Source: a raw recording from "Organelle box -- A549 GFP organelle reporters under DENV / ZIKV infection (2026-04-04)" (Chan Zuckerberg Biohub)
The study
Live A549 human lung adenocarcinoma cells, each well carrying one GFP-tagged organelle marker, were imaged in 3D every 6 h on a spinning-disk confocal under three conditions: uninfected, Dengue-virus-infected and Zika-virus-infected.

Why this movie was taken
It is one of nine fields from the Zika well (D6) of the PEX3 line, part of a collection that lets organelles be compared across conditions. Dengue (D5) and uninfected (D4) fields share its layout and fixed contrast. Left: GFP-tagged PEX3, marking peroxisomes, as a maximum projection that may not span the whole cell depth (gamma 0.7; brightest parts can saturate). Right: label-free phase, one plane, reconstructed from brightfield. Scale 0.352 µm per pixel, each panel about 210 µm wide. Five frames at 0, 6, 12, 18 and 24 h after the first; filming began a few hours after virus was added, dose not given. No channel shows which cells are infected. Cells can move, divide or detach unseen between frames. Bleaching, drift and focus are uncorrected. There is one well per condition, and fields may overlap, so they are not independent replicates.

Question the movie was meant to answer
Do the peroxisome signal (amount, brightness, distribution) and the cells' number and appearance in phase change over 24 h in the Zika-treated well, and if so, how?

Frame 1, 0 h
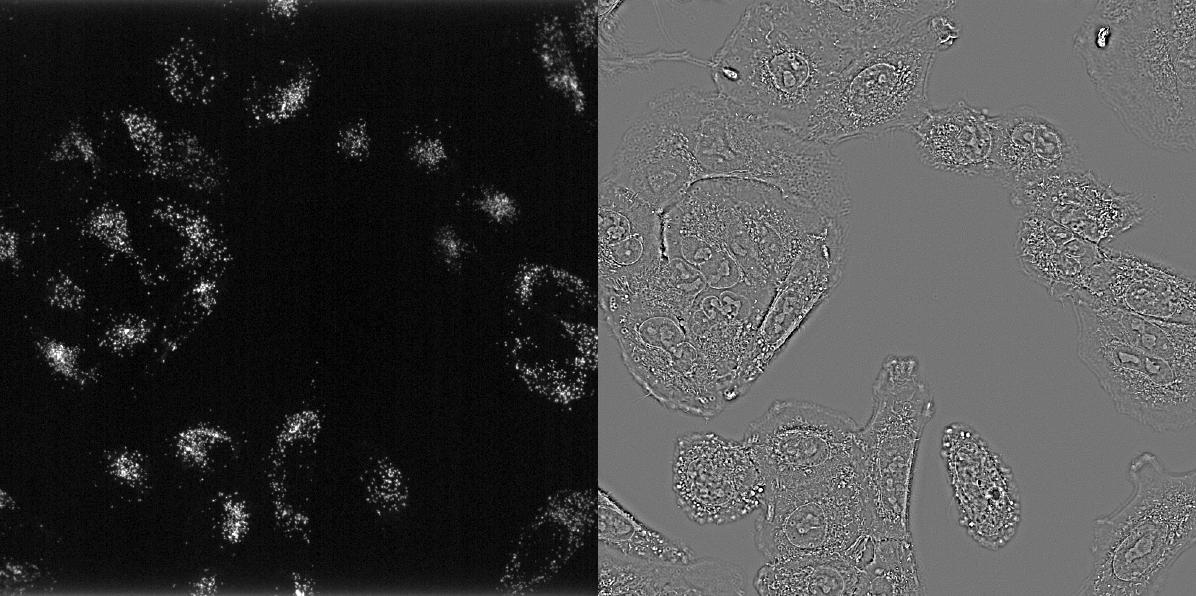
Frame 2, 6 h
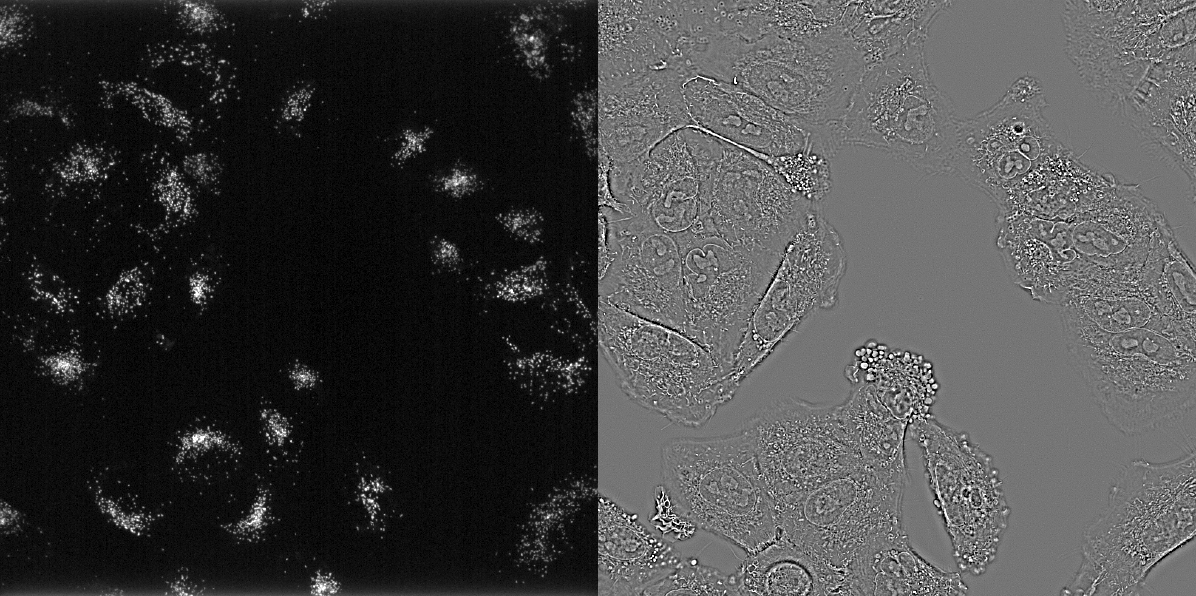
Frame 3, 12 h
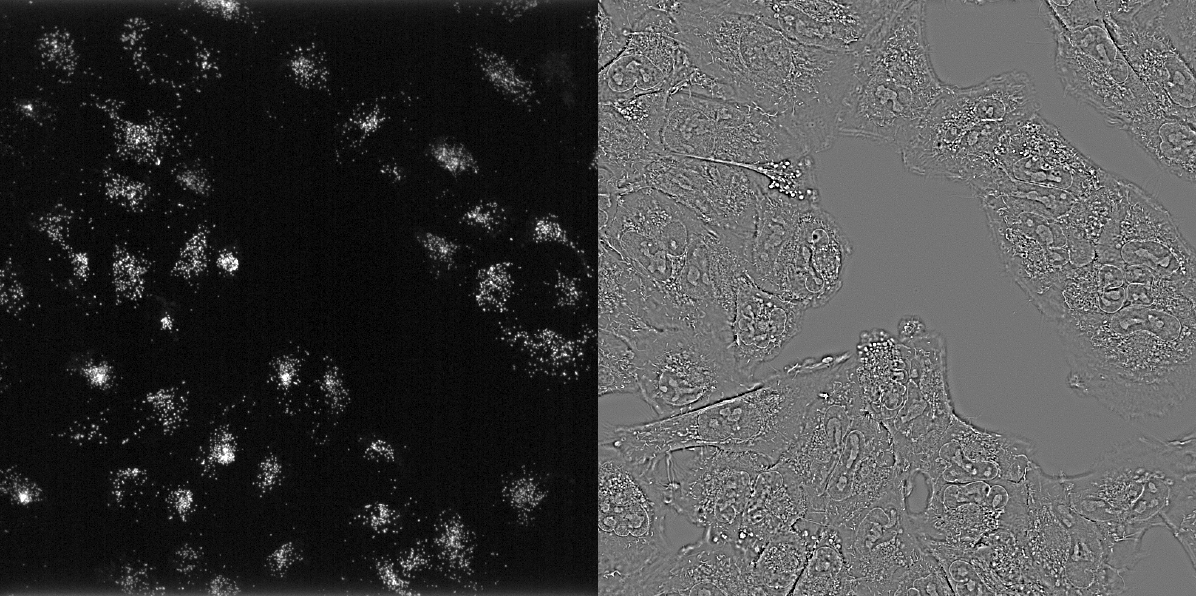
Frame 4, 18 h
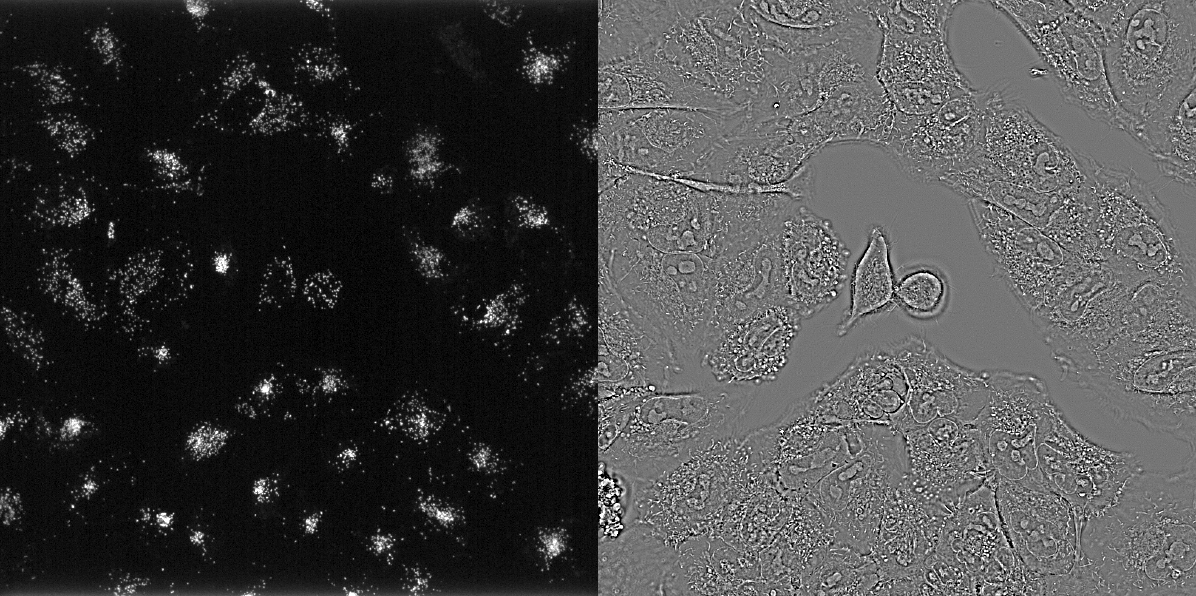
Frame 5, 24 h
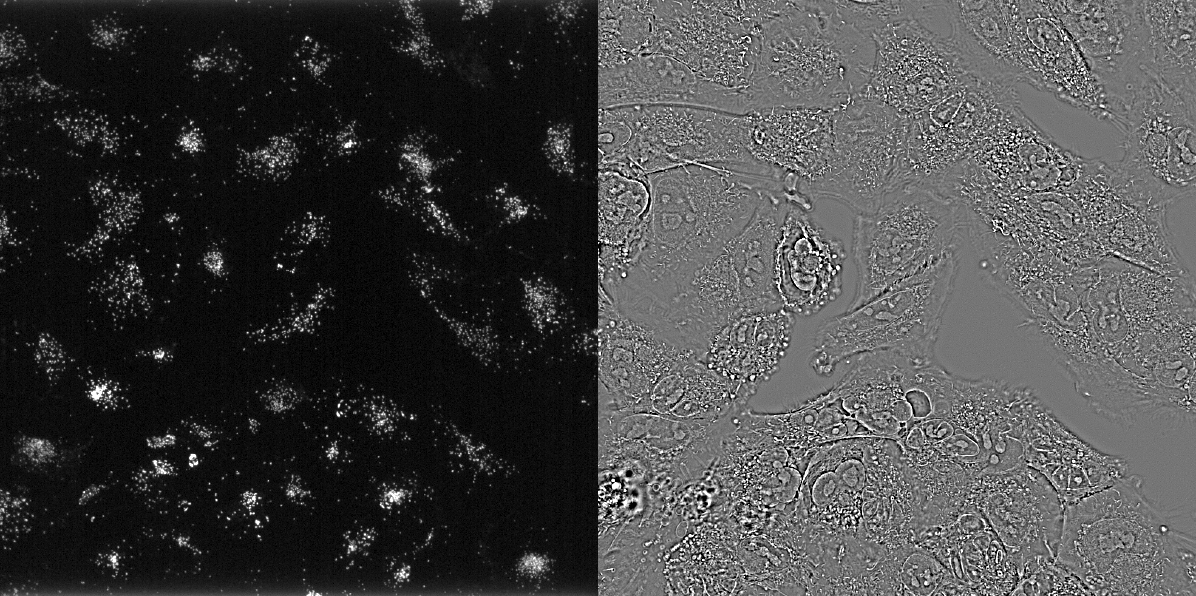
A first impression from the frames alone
Peroxisomes tighten beside the nucleus at 12-18 h, unevenly between neighbours. In the frames, broad PEX3 crescents at 0-6 h give way to compact patches, many with bright cores at 18 h, while nearby cells keep scattered puncta. The earlier notes measured tighter clusters than in similarly filled uninfected fields, with no fall in total signal, so this looks like redistribution rather than loss. From other work, Zika rearranges microtubules and ER around the nucleus, and peroxisomes move on microtubules. A link to infection is inference. The cell-to-cell mosaic could mark infected cells, but crowding, cell thickness and cell-cycle stage could also produce it.

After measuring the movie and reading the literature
One Zika-well colony tightens its peroxisome clusters
In one group of cells in a Zika-treated well, 13 of 16 peroxisome clusters were unusually tight 18 hours into filming, against about 10 of 147 uninfected clusters of similar spacing and brightness, but two other fields of that well did not show it, so a link to the virus is untested.

The tests that would tie this to Zika (viral antigen per cell, centrosome staining, the 3D stack, replicate wells) cannot be run here, and the one repeat available went against it: 0 of 2 other Zika fields show the effect at this strength.

Peroxisomes ride on microtubules, so their spread reflects cell shape, the position of the microtubule centre and what else fills the space beside the nucleus. The first reader saw broad crescents give way to compact patches, unevenly between neighbours.

The change is real in one colony. In the lower group the area holding half of each cluster's signal fell from 45 to 22 µm² between 0 and 18 h and was 25 µm² at 24 h, at all three segmentation scales. At 18 h, 13 of 16 clusters held over half of their signal within 3 µm of the peak, against about 10 of 147 uninfected clusters of similar spacing and signal; those 147 repeat cells across frames. The left colony and right chain change much less, so the contrast is mostly between colonies. Compact patches beside the nucleus are normal in uninfected cells; the degree is unusual. The tightest 12-cluster neighbourhood scored 0.65 here, 0.41 uninfected, 0.39 and 0.42 in the other Zika fields and 0.47 in the Dengue field.

Several measurements cut the other way. Adjusted for signal and spacing, 14 of 16 clusters are tight at 18 h but only 7 of 20 at 24 h. Compared as whole fields, ZIKV_1 at 18 h does not differ from UN_0 at 24 h (p=0.33). The autocorrelation agrees in direction but a sparse uninfected tile reads as low.

Could the projection have made it? In part: a maximum projection makes taller cells look tighter, and depth is unavailable. Stable isolated-spot width, little clipping and the smaller change elsewhere in the frame argue against it as the whole cause.

Redistribution is favoured over loss, since field signal and spot number rise; signal per cluster falls about as division predicts. Simple crowding fits imperfectly, because spacing shrinks further at 24 h while tightness eases. I favour a local state of a dividing, perhaps stressed colony, with a focus of infected cells as the main rival.

That rival has a precedent. Zika replication zones gather at the microtubule centre in A549 cells, and hepatitis C relocates peroxisomes near replication complexes; Zika papers opened report fewer peroxisomes. What would be new is peroxisomes joining the Zika site. This movie shows tightening in one colony, not that cause.

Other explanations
1. A focus of infected cells whose peroxisomes gather at the pericentrosomal replication site (about 27%). For: plausible timing; published asymmetric replication zones in about 80% of Zika-infected A549 cells at 24 hpi and bean-shaped nuclei in SNB19; weaker tightening in the Dengue field. Against: not repeated in 2 of 2 other Zika fields; no infection marker; indented nuclei and patches also occur uninfected; partial relaxation at 24 h.
2. Clonal trait or cell-cycle synchrony of one colony (about 13%). For: spatially coherent. Against a fixed trait: the group was ordinary at 0-6 h. Synchrony is untested.
3. Projection depth, focus or clipping (about 10%). The archive's maximum projection may miss depth and makes tall cells look tighter; this cannot be excluded without the stack. Against it as the whole cause: isolated-spot width is stable (1.78-1.95 px), and other groups in the same frame change much less. Clipped pixels are few (0.11%; about 4% of core pixels over the whole frame) and would understate core share.
4. Loss leaving a remnant core: not favoured, as field signal and spot count rise; not excluded per cell, as signal per cluster falls.

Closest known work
Nearest: PMC13288479 (opened, passages): Zika and West Nile replication vesicles gather at the microtubule-organising centre in A549, about 80% of Zika-infected cells by 24 hpi. Same cells and virus; a search of it for 'peroxisom' found no match. What would be left as new is that peroxisomes go there too, which is untested here.
PMC10551450 (opened, passages): hepatitis C relocates peroxisomes near replication complexes in Huh-7. Same kind of event, different virus.
PMC8699624 (opened, passages): compact juxtanuclear Zika viroplasm with microtubules, centrosome and Golgi, bean-shaped nuclei, in SNB19. The passages returned do not mention peroxisomes.
PMC6678468 (opened, passages): Zika lowers peroxisome number in fetal astrocytes and U251; number, not position.
PMC8874546 (opened, passages): Zika capsid lowers peroxisome abundance in A549; abundance, not position.
PMC7381349 (opened, one passage): organelle reorganisation in Zika infection; the one peroxisome passage is introductory.
PMC10754076 (opened, one passage): flavivirus gathers ER near the nucleus; no peroxisome passage returned.
PMC7708840 (not opened; abstract opening only): dense central ER in Zika infection.

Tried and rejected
Whole-field comparisons: ZIKV_1 0-6 h versus 12-24 h p=0.009, Dengue p=0.04, UN_3 p=0.09, UN_0 p=0.41. ZIKV_1 at 18 h versus UN_0 at 24 h p=0.33 (no difference), versus UN_3 at 18 h p=0.025, versus ZIKV_2 at 18 h p=0.006. These ignore clustering within fields and are descriptive.
Regression on signal and spacing explains only 32% of spread in uninfected clusters, so matching is weak.
Punctum counts, size and isolation: no clear separation by condition. Bright blobs: 25 in ZIKV_1 at 18 h, but 33 in DENV_5 at 12 h.
Indented nuclei as a sign of infection: also in uninfected cells, so not counted.
Not done: tracking of single cells between 6 h frames (cells may have moved into the lower group), nucleus segmentation, measured peroxisome-nucleus distance, cell area or height, summed signal of the lower group alone.

